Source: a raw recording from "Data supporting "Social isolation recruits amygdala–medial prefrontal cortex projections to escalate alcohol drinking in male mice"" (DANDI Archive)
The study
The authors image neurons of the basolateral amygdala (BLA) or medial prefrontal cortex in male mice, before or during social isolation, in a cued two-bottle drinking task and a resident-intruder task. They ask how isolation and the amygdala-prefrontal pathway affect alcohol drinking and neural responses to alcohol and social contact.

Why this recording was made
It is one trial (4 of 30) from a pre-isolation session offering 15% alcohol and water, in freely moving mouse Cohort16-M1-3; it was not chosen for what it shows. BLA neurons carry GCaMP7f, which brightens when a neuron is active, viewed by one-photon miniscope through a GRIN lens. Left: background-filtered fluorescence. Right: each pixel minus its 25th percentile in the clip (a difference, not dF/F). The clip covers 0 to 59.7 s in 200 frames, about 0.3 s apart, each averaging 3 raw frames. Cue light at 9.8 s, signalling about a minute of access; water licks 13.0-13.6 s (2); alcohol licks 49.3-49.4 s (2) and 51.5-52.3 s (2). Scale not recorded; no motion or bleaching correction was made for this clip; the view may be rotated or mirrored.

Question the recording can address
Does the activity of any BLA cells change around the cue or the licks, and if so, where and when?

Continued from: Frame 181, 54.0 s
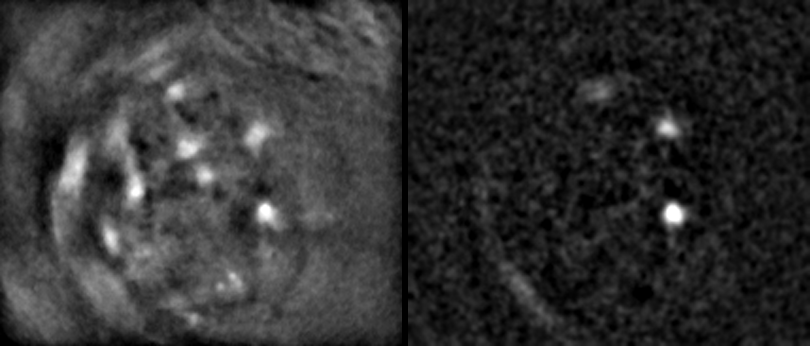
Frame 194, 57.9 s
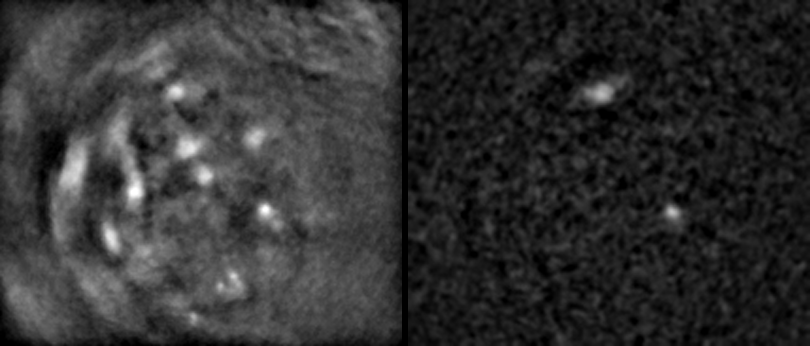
The close-pair neuron fires a longer bout than one short burst, starting after the licks and continuing without any. It stays near maximum through 55.2 s, falls to under half by 55.8-56.1 s, rebounds at 56.4 s and is down to about a third by 57.9 s. Fresh spikes on falling calcium best explain the rebound, because its neighbours hold their places.

The second burster clears most of its lick-time calcium by 57.9 s. Its fall is slow, with a half-decay near two seconds and a small pause around 55 s, longer than after its earlier bursts, so a few trailing spikes are likely. This supports a real burst with the second alcohol licks.

The dim patch beside another steady soma now looks like a cell: it strengthens by 54.3-54.9 s, falls to about half, then jumps again at 57.6 s, higher than before, and is already fading at 57.9 s, with a dark surround while other somata show no edges. Its breadth suggests it lies slightly out of focus. This second rise comes over five seconds after licking, so a direct lick response is unlikely, though a delayed effect or behaviour could contribute.

The notched-cluster and cue-time neurons stay silent. The flank band fades by about 55.8 s, independently of these cells.

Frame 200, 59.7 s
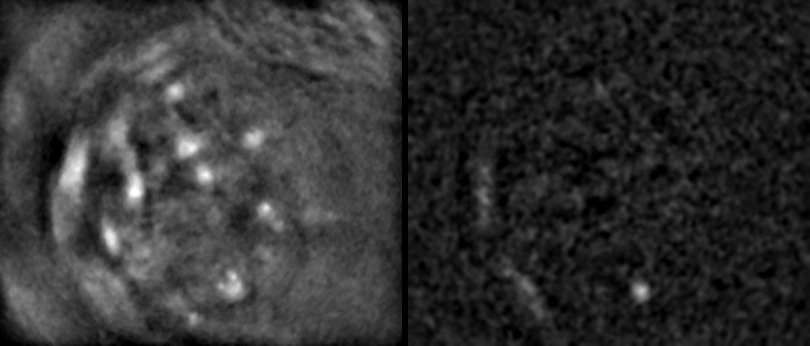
The notched-cluster neuron resumes its intermittent firing while the cells active after the alcohol licks recover. Its soma, dark at 57.9 s, brightens at 58.2 s, dips at 58.8 s, then rebounds and stays bright from 59.1 to 59.7 s, as two small groups of spikes would produce. This ends its longest pause, about ten seconds spanning the alcohol licks. The pause began before contact, so inhibition by alcohol cues or licking is only a guess.

The close-pair neuron has almost cleared its calcium by 59.4 s, while the broad, probably out-of-focus cell still holds about a quarter of its peak at 59.7 s. Elongated flank bands brighten at 59.7 s without matching somata, again suggesting tissue shift or blood absorption.

Over the trial, activity is sparse and cell-specific: one neuron bursts at the cue and another with the second alcohol licks, but the same two somata also burst without these events, so selectivity needs the other trials.

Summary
BLA neurons fire in brief bursts. Spikes admit calcium, GCaMP7f brightens within about 0.3-0.6 s, and the signal fades over one to four seconds as calcium is cleared. Most visible somata glow steadily and rarely fire. The notched-cluster neuron flashes weakly and repeatedly, active at 0.0 s and many times from 8.1 to about 47 s, then silent until 58.2 s. A second neuron bursts strongly as the cue light comes on (9.9 s) and clears by 14.7 s; the same soma bursts from 25.5 s and 42.9 s without cue or lick. A far-side neuron fires a small event at 18.0 s, a clear one at 23.1 s and a large burst at 27.0 s, more briefly at 41.7-42.0 s, and strongly with the second alcohol licks (from 51.9 s, peak 52.5 s). A close-pair neuron then fires from 54.0 s, rebounding at 56.4 s, and a broad, probably out-of-focus cell starts with it and fires again at 57.6 s. No visible soma fires strongly throughout access. A branching process lights up abruptly at 11.1, 16.2 and 19.8 s and decays over seconds, probably dendritic calcium; the slower flank bands more likely reflect focus, tissue position or blood absorption.

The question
Partly. Yes, individual cells change near events. The cue-time neuron is dark at 9.6 s and strong at 9.9 s, close to the 9.8 s light. The far-side neuron is silent at 51.6 s, brighter at 51.9 s and near maximum to 53.1 s, with the second alcohol licks. The first alcohol licks draw no clear response (49.5-51.3 s); near the water licks only the notched-cluster cell flashes, and its rise (12.6 s) precedes the first lick (13.0 s). Both strong bursters also fire without these events (25.5 and 42.9 s; 23.1, 27.0 and 41.7 s), so one trial cannot separate response from coincidence. Dim cells, and decreases below an already low floor, would be missed.

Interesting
1. The notched-cluster neuron is silent for about ten seconds spanning the alcohol licks, twice its next longest pause. Approach or consumption might suppress it, or it may be chance. Confidence in the pause is fairly high, in its cause low: it began before contact. Compare its event rate around alcohol and water licks across all 30 trials against shuffled times.

2. Neurons seem to have different firing styles: frequent small events in one cell, rare large bursts in others. These could be interneurons and principal neurons, or differences in input or indicator level. The contrast is moderately sure, cell identity a guess. Extract traces over the session and use cell-type-specific labelling.

3. A long branching process ends at the far-side neuron, yet its three rises, each decaying by half in two to three seconds, do not coincide with any clear burst of that soma, and that soma's bursts do not light the process. It could be a dendrite with its own calcium events, or belong to an unseen cell. Sideways movement is unlikely: the somata barely move, and the largest shift in the clip (34.5-35.1 s) does not bring it out. A focus change is not excluded, because a flank band steps up at the same three moments. Confidence in calcium is moderate. A calcium-independent reference fluorophore or two-photon imaging would test this.

